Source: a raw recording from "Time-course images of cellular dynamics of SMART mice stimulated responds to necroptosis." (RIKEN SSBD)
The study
Primary peritoneal macrophages and embryonic fibroblasts from transgenic mice expressing SMART, an ECFP/Ypet FRET sensor built on an MLKL fragment, were filmed with or without cell-death stimuli, some with a RIPK3 inhibitor or lacking Ripk3 or Mlkl. The collection was made to follow RIPK3-MLKL activation in living cells.

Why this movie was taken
It is the untreated condition for wild-type fibroblasts, for comparison with TNF + BV6 + zVAD, with or without GSK'872. Whether these cells were primed with IFN-beta is unknown. Left, grey: summed CFP + FRET fluorescence. Right: FRET/CFP ratio relative to the first two frames, blue (0.8 or less), cyan, green, yellow, red (1.4 or more); higher means more RIPK3-MLKL activation. Hue is unreliable in dim areas and at moving edges; bleaching is not corrected. Widefield, 60x, 37 C, 0.107 µm/pixel after 2x enlargement. Ten frames, 5 min apart as listed (0 to 45 min, no timestamps), a cropped excerpt of a 60-frame recording, start unknown.

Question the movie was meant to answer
Without a death stimulus, do the sensor ratio and the cells' shape change over time, and if so where and how?

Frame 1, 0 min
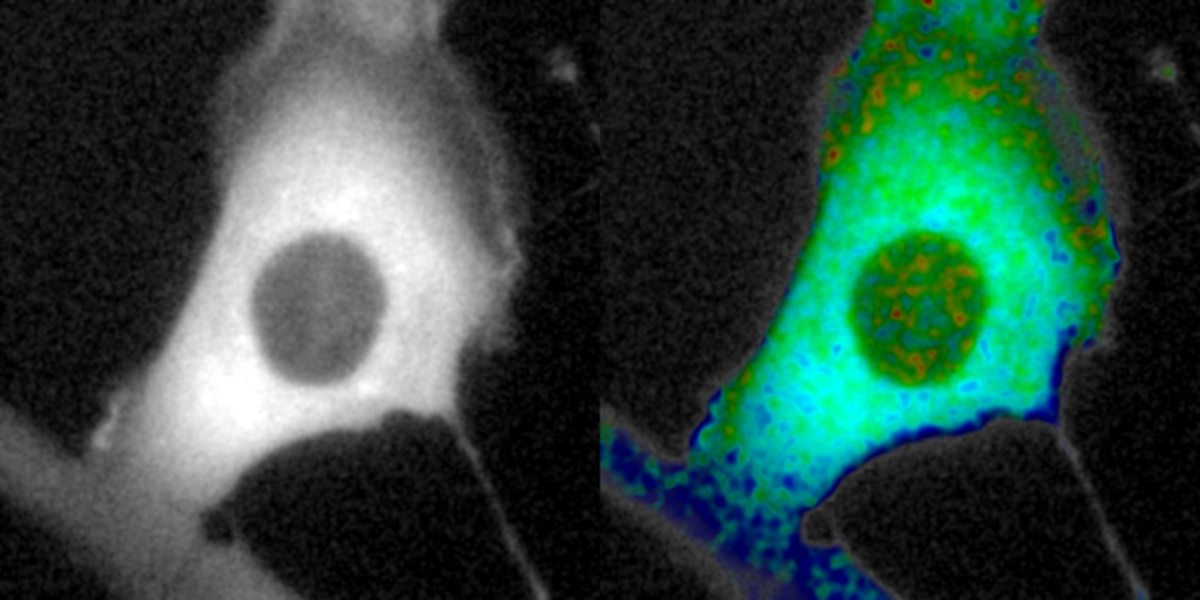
This is a mouse embryonic fibroblast carrying SMART, in which a fragment of MLKL's kinase-like domain links ECFP to Ypet. Its FRET rise depends on RIPK3 and MLKL, and earlier cell-line work found that it follows oligomerised MLKL moving to the plasma membrane rather than phosphorylation of the sensor itself [PMC6203740]. In necroptosis, known from other work, TNF receptor signalling with IAPs and caspases blocked lets RIPK1 and RIPK3 assemble. RIPK3 then phosphorylates MLKL, which oligomerises and permeabilises the plasma membrane, so the cell swells and leaks. Here no stimulus is given, and the test is whether the sensor and cell shape stay stable on their own.

The cell looks alive and adherent. It is well spread, with an intact smooth oval nucleus, a thin ruffled lamella along one flank, and a concave edge between anchored corners, probably held by contractile actin. A fine process, perhaps a retraction fibre, runs from one corner, and a neighbouring cell's arm meets or underlies the cell's base. The sensor fills the cytoplasm without clumps and is much weaker over the nucleus, consistent with cytosolic retention and an intact membrane.

The cell body's ratio lies close to baseline, as expected for a frame that probably helps set that baseline, so it cannot itself rule out prior activity. It is already graded, about 5% higher toward the far end than toward the base. The speckled higher values over the nucleus and thin periphery, and the low values at edges and in the neighbour, fall where dim signal makes ratios unreliable.

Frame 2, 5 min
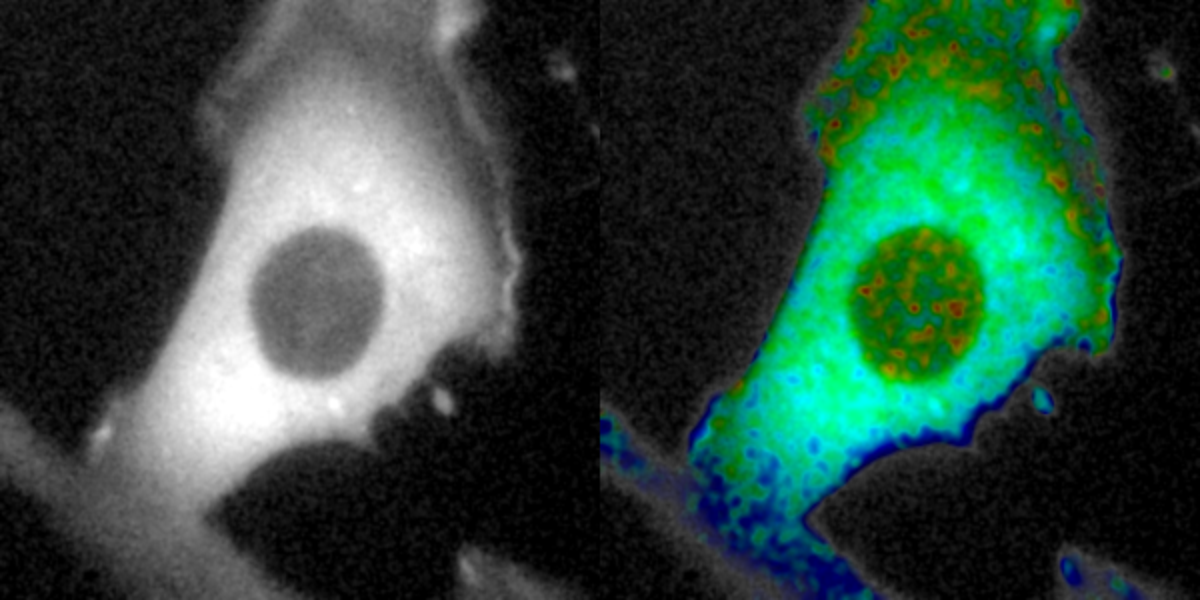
The fibroblast has let go of one anchored corner, a normal retraction step in a crawling or reshaping cell. The corner that carried the fine process has pulled back toward the nucleus, leaving a ragged, scalloped edge. The process is gone, and a small sensor-containing body lies detached just outside the cell. Adhesions there probably failed under actomyosin tension, so the fibre broke or recoiled and left a remnant; a shed membrane fragment is also possible. This supports reading the process as a retraction fibre under load.

Meanwhile, the cell spreads a thin lamella on the opposite flank near its far end, while its other ruffled margin persists. A new tip below the cell probably belongs to a neighbour.

The cell body's ratio stays near baseline, and the low rim along the retracted edge is expected from movement. With the sensor still excluded from a smooth nucleus and no swelling or general dimming, this local shape change shows no sign of MLKL activation or membrane rupture.

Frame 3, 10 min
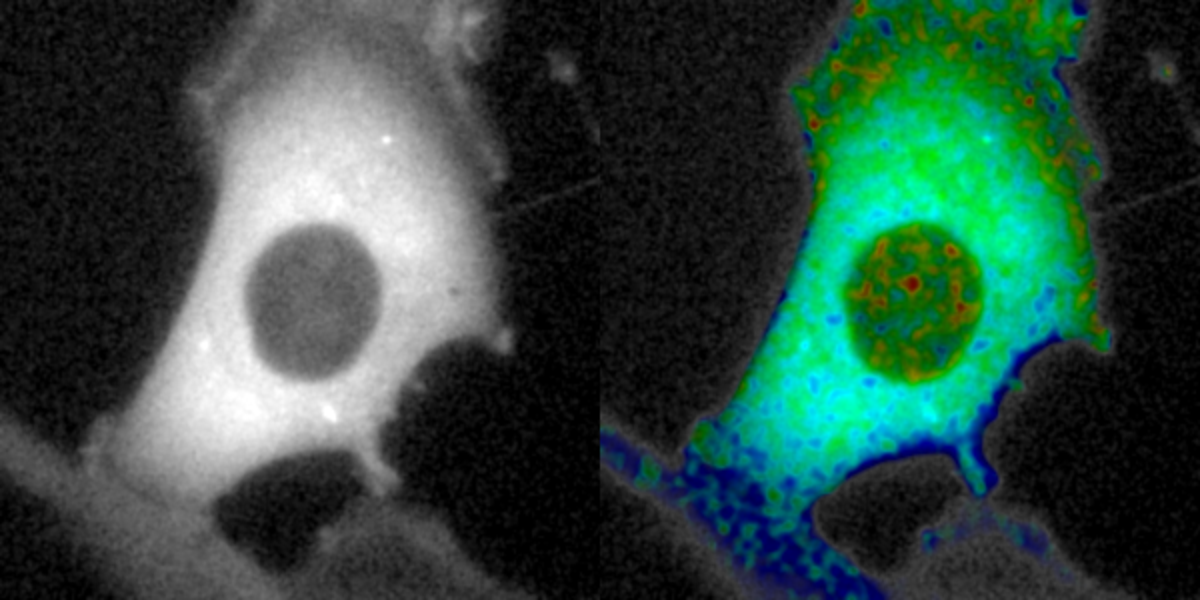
The fibroblast is remodelling its edge again rather than dying. The spur left by the retracted corner has become a short, blunt process, while the scalloped margin beside it has smoothed into a concave arc, probably shaped by contractile actin between remaining adhesions. A neighbour has meanwhile advanced a broad, faint lamella to the process tip. The process may be an actin-driven protrusion or a new tether, but true contact between the cells cannot be resolved.

The small outlying body has gone and a tiny bump lies on the nearby edge, so it may have been reabsorbed through an unseen tether rather than fully detached; drifting away is equally possible. The ruffled flank has drawn in slightly.

A punctum near the base is brighter and others have appeared, perhaps vesicles or small sensor accumulations moving into focus. They show no clear ratio rise. The cell body stays near baseline and the nucleus remains smooth and sensor-poor, so reshaping proceeds without visible MLKL activation or leakage.

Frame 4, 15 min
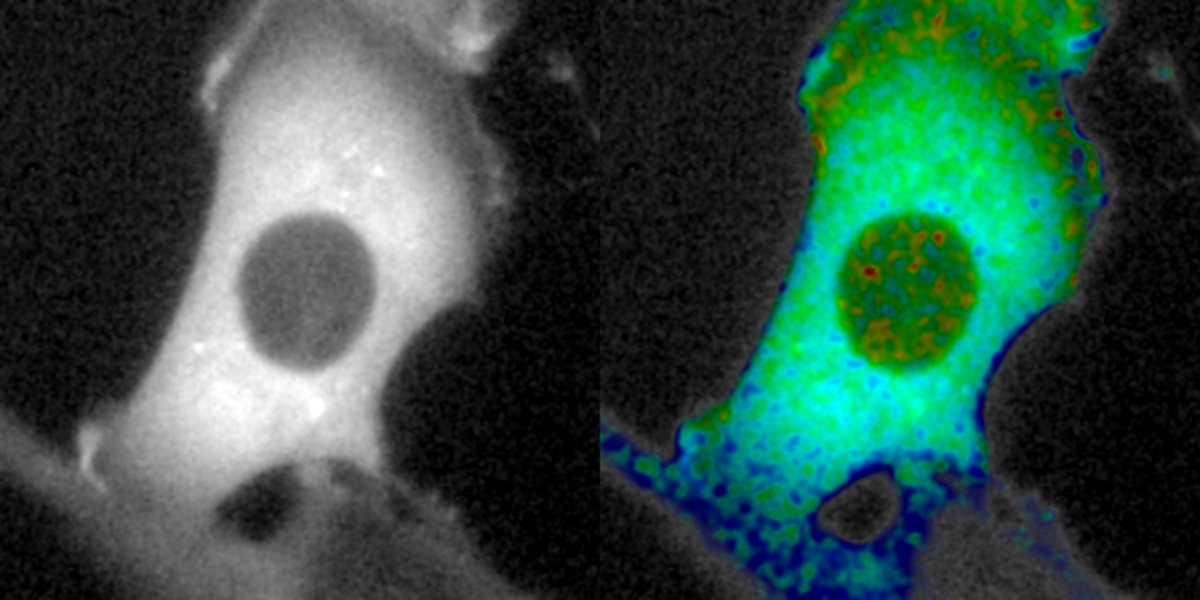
The fibroblast and its neighbour are closing the gap between them, as migrating fibroblasts do when their protrusions meet. The neighbour's thin lamella has advanced to the cell's base, reducing the enclosed space from about 110 to 25 µm², with darker patches near its front where it may be thin or incompletely spread. The short process has broadened into a tapered corner ending at this lamella. That favours a protrusion or tether over a passive remnant, though adhesion and simple overlap look alike here.

Along the concave side, the remaining spur has pulled in and the margin has smoothed. The corner where this side meets the ruffled flank has also drawn back, by about 5 µm, and lost its knob, consistent with actomyosin tension after another anchor was lost. At the far end the thicker cytoplasm is moving into what was thin lamella, and the nucleus has shifted just over a micrometre that way, so the cell's contents are probably being carried toward that end. Brighter folds at the far end and at the base corner on the opposite flank are probably actin-driven ruffles, where membrane stacks up.

More puncta lie around the nucleus, possibly vesicles, without a matching ratio rise. The cell body's ratio remains near baseline and the nucleus is smooth and sensor-poor, so even active contact and retraction bring no clear MLKL activation.

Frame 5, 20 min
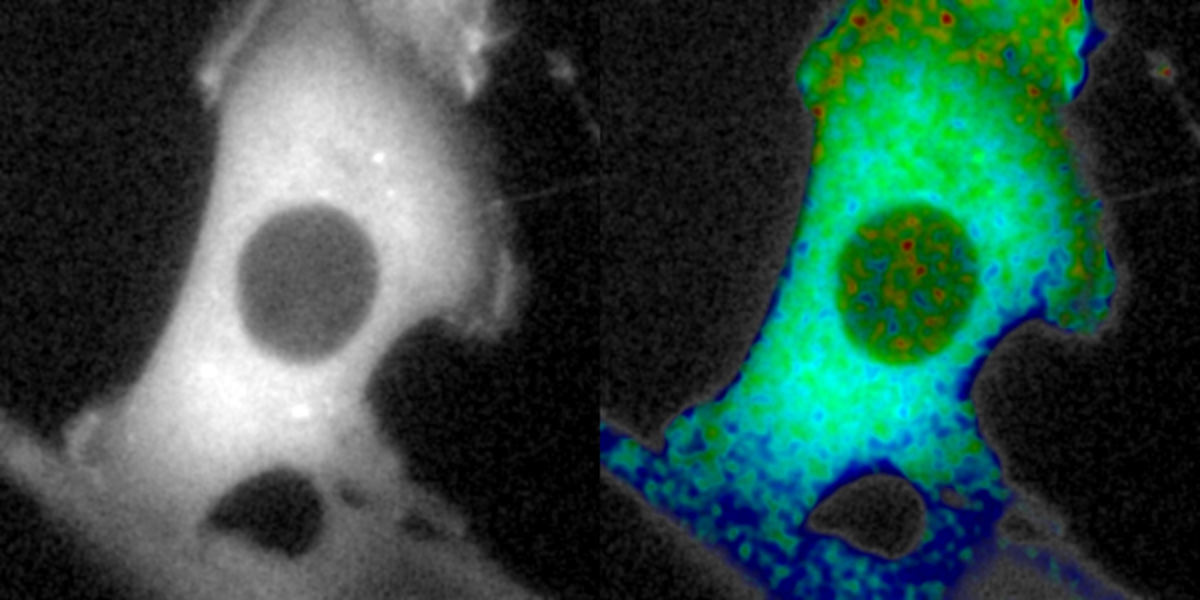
The fibroblast is extending on two fronts while its concave edge stays under tension. On the flank whose corner had just drawn back, it pushes out a thin lobe that now overhangs the concavity, with bright folds along its rim, as expected from actin-driven spreading and ruffling. The adjoining concave margin has drawn slightly toward the nucleus, probably through actomyosin pull between the two anchored sides.

At the base, the corner has broadened into a sensor-containing apron running into the neighbour's lamella, further favouring active protrusion, though overlap still cannot be told from junction formation. The main hole has more than doubled, from about 25 to 59 µm², and thin patches in the lamella beside it now stand out as small sharp gaps, so the cells bridge in some places while membrane withdraws in others.

The cell body's ratio stays near baseline, and higher specks lie mainly over the thin periphery and dim nucleus. With the nucleus still sensor-poor and no general swelling or abrupt sensor loss, nothing indicates MLKL activation or leakage.

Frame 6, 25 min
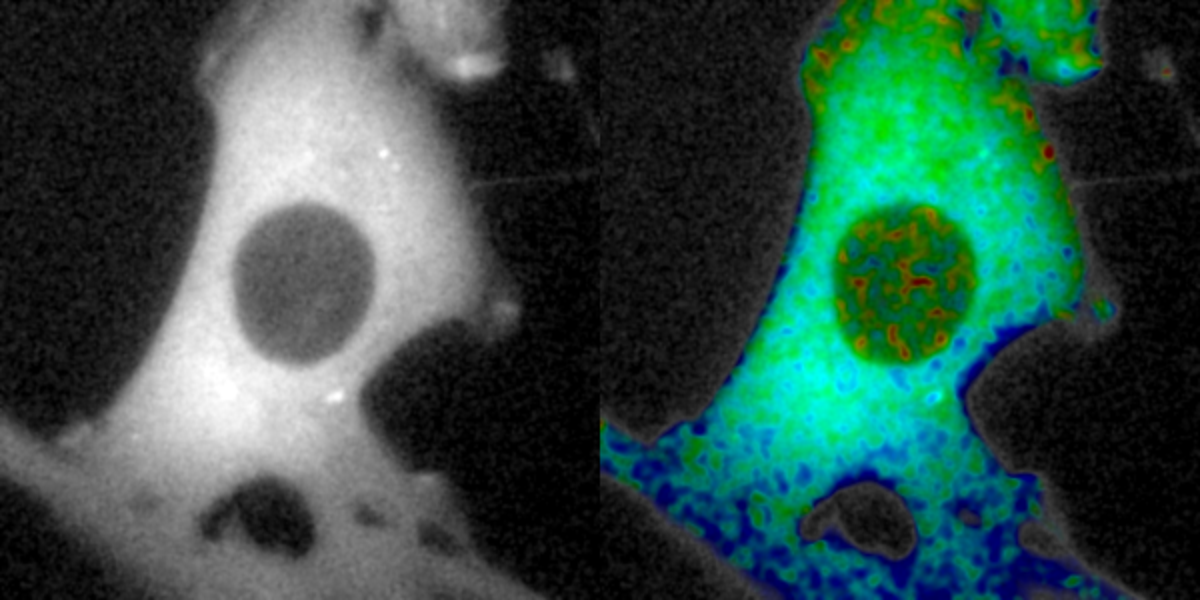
The fibroblast now withdraws much of the thin lobe it had pushed over the concavity, so that protrusion did not become a stable leading edge. The upper part of the lobe has drawn in by 2 to 3 µm and its long rim fold is gone, while a triangular remnant with a small bright knob still reaches as far out at the corner. Probably few adhesions held the upper part, where actin retrograde flow and myosin pull outpaced assembly, and the corner kept some anchorage. A fine fibre still runs outward from this flank, likely a surviving tether.

At the far end, the thick cell body keeps filling what was thin lamella. The ruffled sheet beside it has become a rounded, bright-rimmed lobe, with a dark gap opening between them. The sheet may belong to a neighbour now parting from the body, or be a part of this cell joined beyond the view. At the base, the corner fold has subsided and the hole is partly refilled along one side, so bridging continues to fluctuate.

The cell body's ratio has not risen toward the far end; the slight gradient there matches the one present at the start. More of that region looks elevated because brighter cytoplasm now occupies it. The nucleus remains smooth and sensor-poor, so the retraction looks like ordinary edge turnover rather than necroptosis.

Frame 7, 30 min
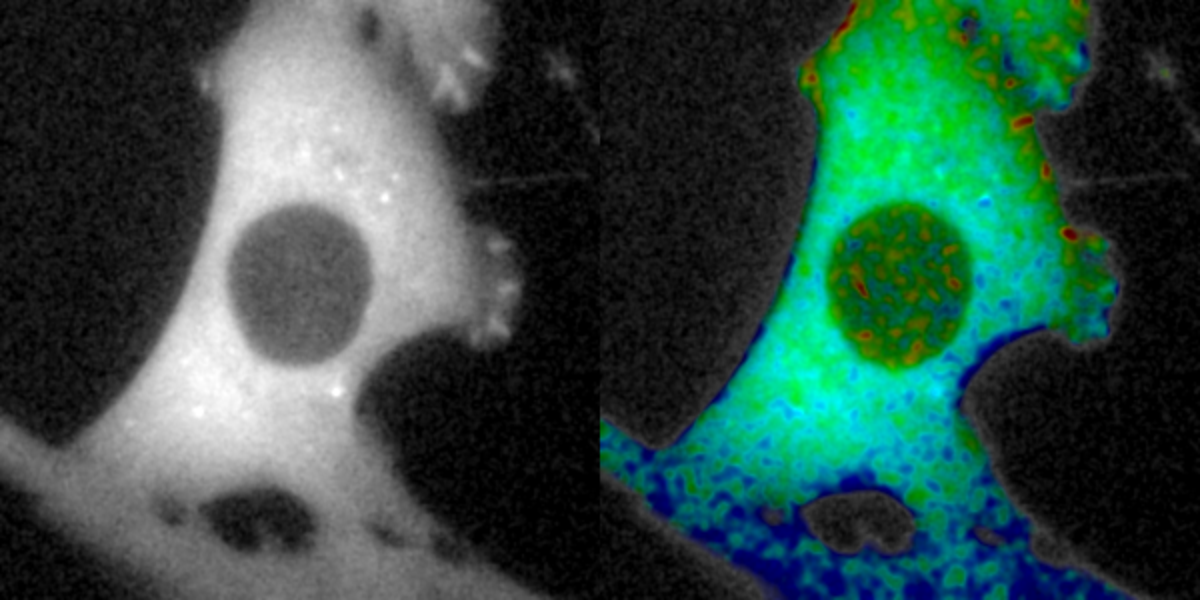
The fibroblast pushes out again where it had just withdrawn, so this flank is cycling between protrusion and retraction rather than abandoning the site. The small knob at the corner has grown into a thin lobe with bright folds along its rim, probably as renewed actin assembly outpaces retrograde flow and poorly anchored membrane lifts into ruffles. The far-end lobe has also become more ruffled. The dark gap beside it has narrowed only slightly, which does not settle whether the sheet is a neighbour's or a part of this cell joined out of view.

At the base, the last spur has merged into a smooth margin and the small side gaps have partly filled, while the main hole persists in a flatter shape and a thin spot shows on its other side, so bridging is still uneven.

More puncta are visible around the nucleus, perhaps vesicles entering focus, without a clear ratio rise. The slight far-end elevation is unchanged from the start. The sensor-poor nucleus and well-spread body again give no sign of MLKL activation or leakage.

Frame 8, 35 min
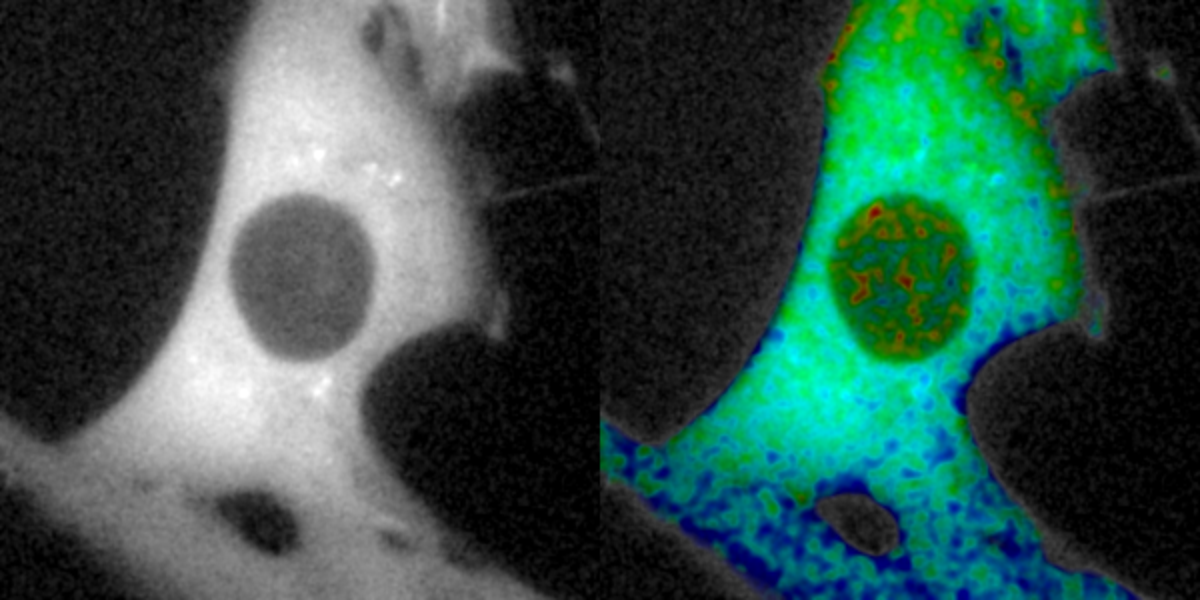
The fibroblast draws its flank lobe in again, leaving a dim folded sliver that still reaches nearly as far out at the corner. The lobe was broad at 20 and 30 min and reduced at 25 and 35 min, which fits repeated actin-driven extension and myosin-assisted withdrawal at a poorly anchored site. In rat embryonic fibroblasts, the leading edge protrudes for about 38 s and retracts for about 28 s per cycle [PMC4167701], so frames every 5 min could miss several faster cycles here.

At the far end, the rounded ruffled lobe has become a pointed corner with a concave edge beneath it. The tip has probably gained adhesion while tension draws in the membrane beside it. The dark gap there has become elongated patches, so its ownership is still uncertain. A small bump on the opposite margin has flattened. At the base, the hole has shrunk from about 42 to 24 µm² into a smooth oval as thin lamella fills its sides.

Puncta have regrouped near the nucleus, suggesting vesicle movement or focus changes, without a clear ratio rise. The far-end elevation remains slight, and the nucleus stays sensor-poor, so repeated reshaping still shows no evidence of MLKL activation or leakage.

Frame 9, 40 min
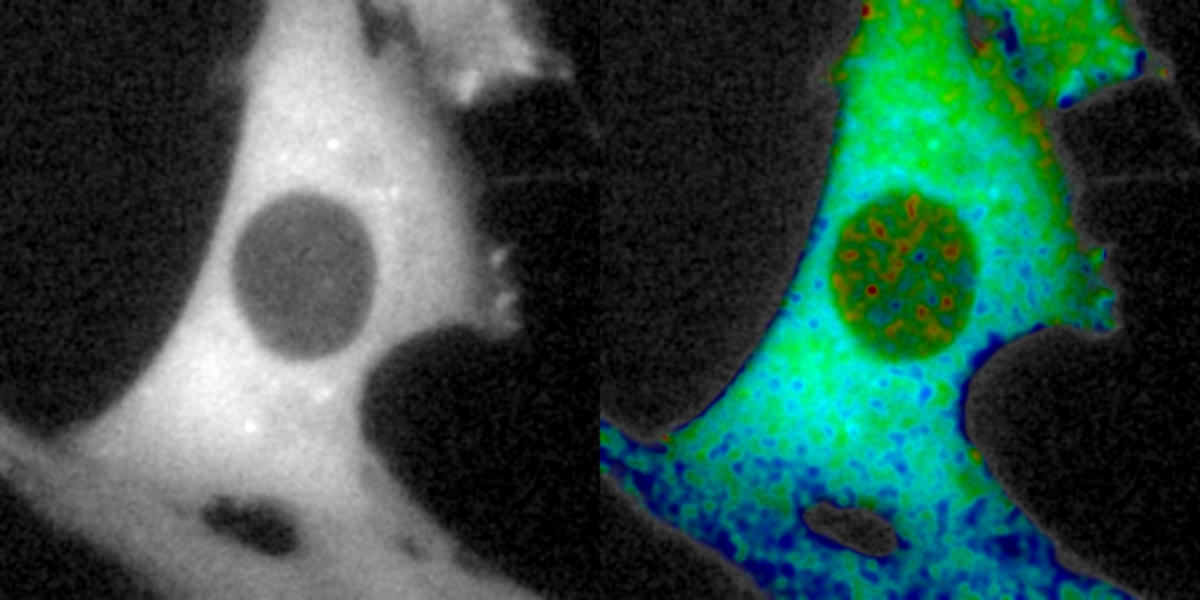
The fibroblast extends its flank lobe again, now with bright folds and small projections along the rim, consistent with renewed actin assembly and ruffling of weakly anchored membrane. The lobe was broad at 20, 30 and 40 min and reduced in between, but this alternates at the sampling limit, so the apparent 10 min period may be an artefact of faster or irregular cycles. The nearby fibre persists but is fainter.

At the far end, the cell body has narrowed slightly, and the dark patches have merged into a cleft reaching the edge of view. The sheet beyond it has spread outward with bright ruffles. That separation makes a neighbour's lamella plausible, though a connection outside the view cannot be excluded. The basal hole has flattened without closing.

The far-end ratio elevation remains modest, no higher than the gradient seen from the start. Puncta have shifted without a clear ratio rise. The smooth, sensor-poor nucleus and absence of abrupt swelling or sensor loss still give no evidence of necroptosis.

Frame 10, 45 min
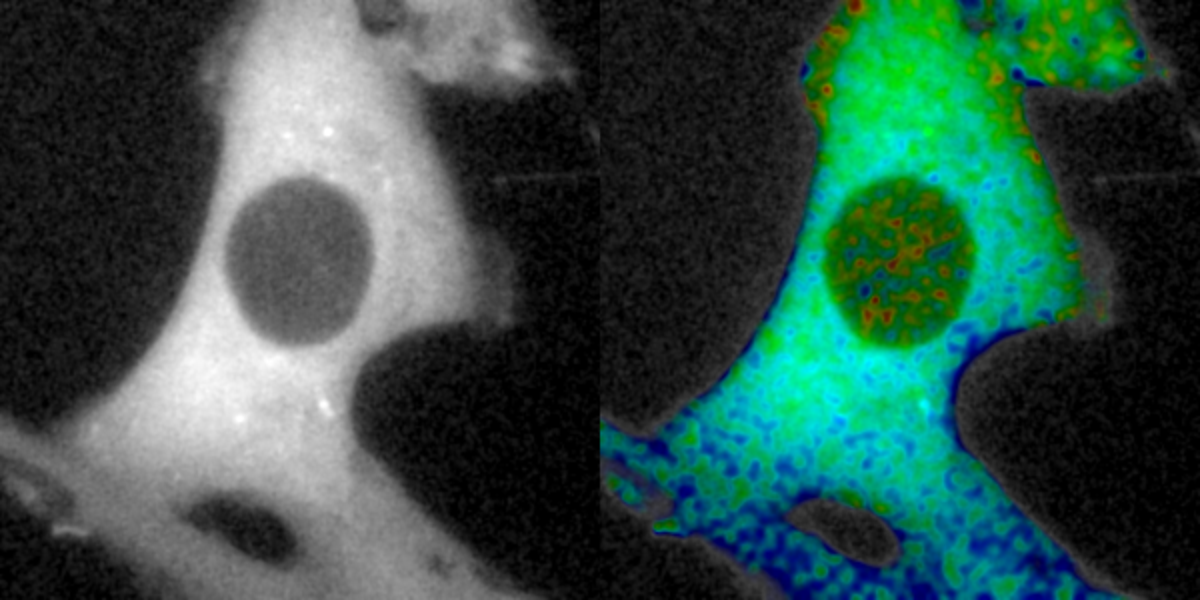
The fibroblast keeps its flank lobe extended this time, but as a thin, smooth sheet without the rim folds. The membrane has probably flattened against the substrate as ruffling subsided. This breaks the alternation of the preceding frames, which favours irregular edge activity sampled coarsely over a regular cycle.

At the far end, the body has widened and a faint new lamella spreads from the opposite margin. The cleft has shrunk to a small gap as the neighbouring sheet again meets or overlaps the body, leaving its ownership unresolved. The nucleus has shifted about 1.7 µm toward this end while the outlying fibre stayed put, so the cell's contents probably moved, perhaps through actomyosin pull. The basal hole has opened slightly, and a fold and small gap have appeared in the neighbour's margin.

The mild far-end ratio gradient is unchanged from the start and has not spread along the flank. Across 45 min, the sensor signal around the nucleus falls by about 13%, but the body as a whole keeps its sensor, so the cytoplasm has probably spread and thinned there rather than leaked. The nuclear outline grows by about a fifth yet stays smooth and sensor-poor, probably flattening with the cell. The cell reshapes repeatedly without a clear, sustained MLKL signal.

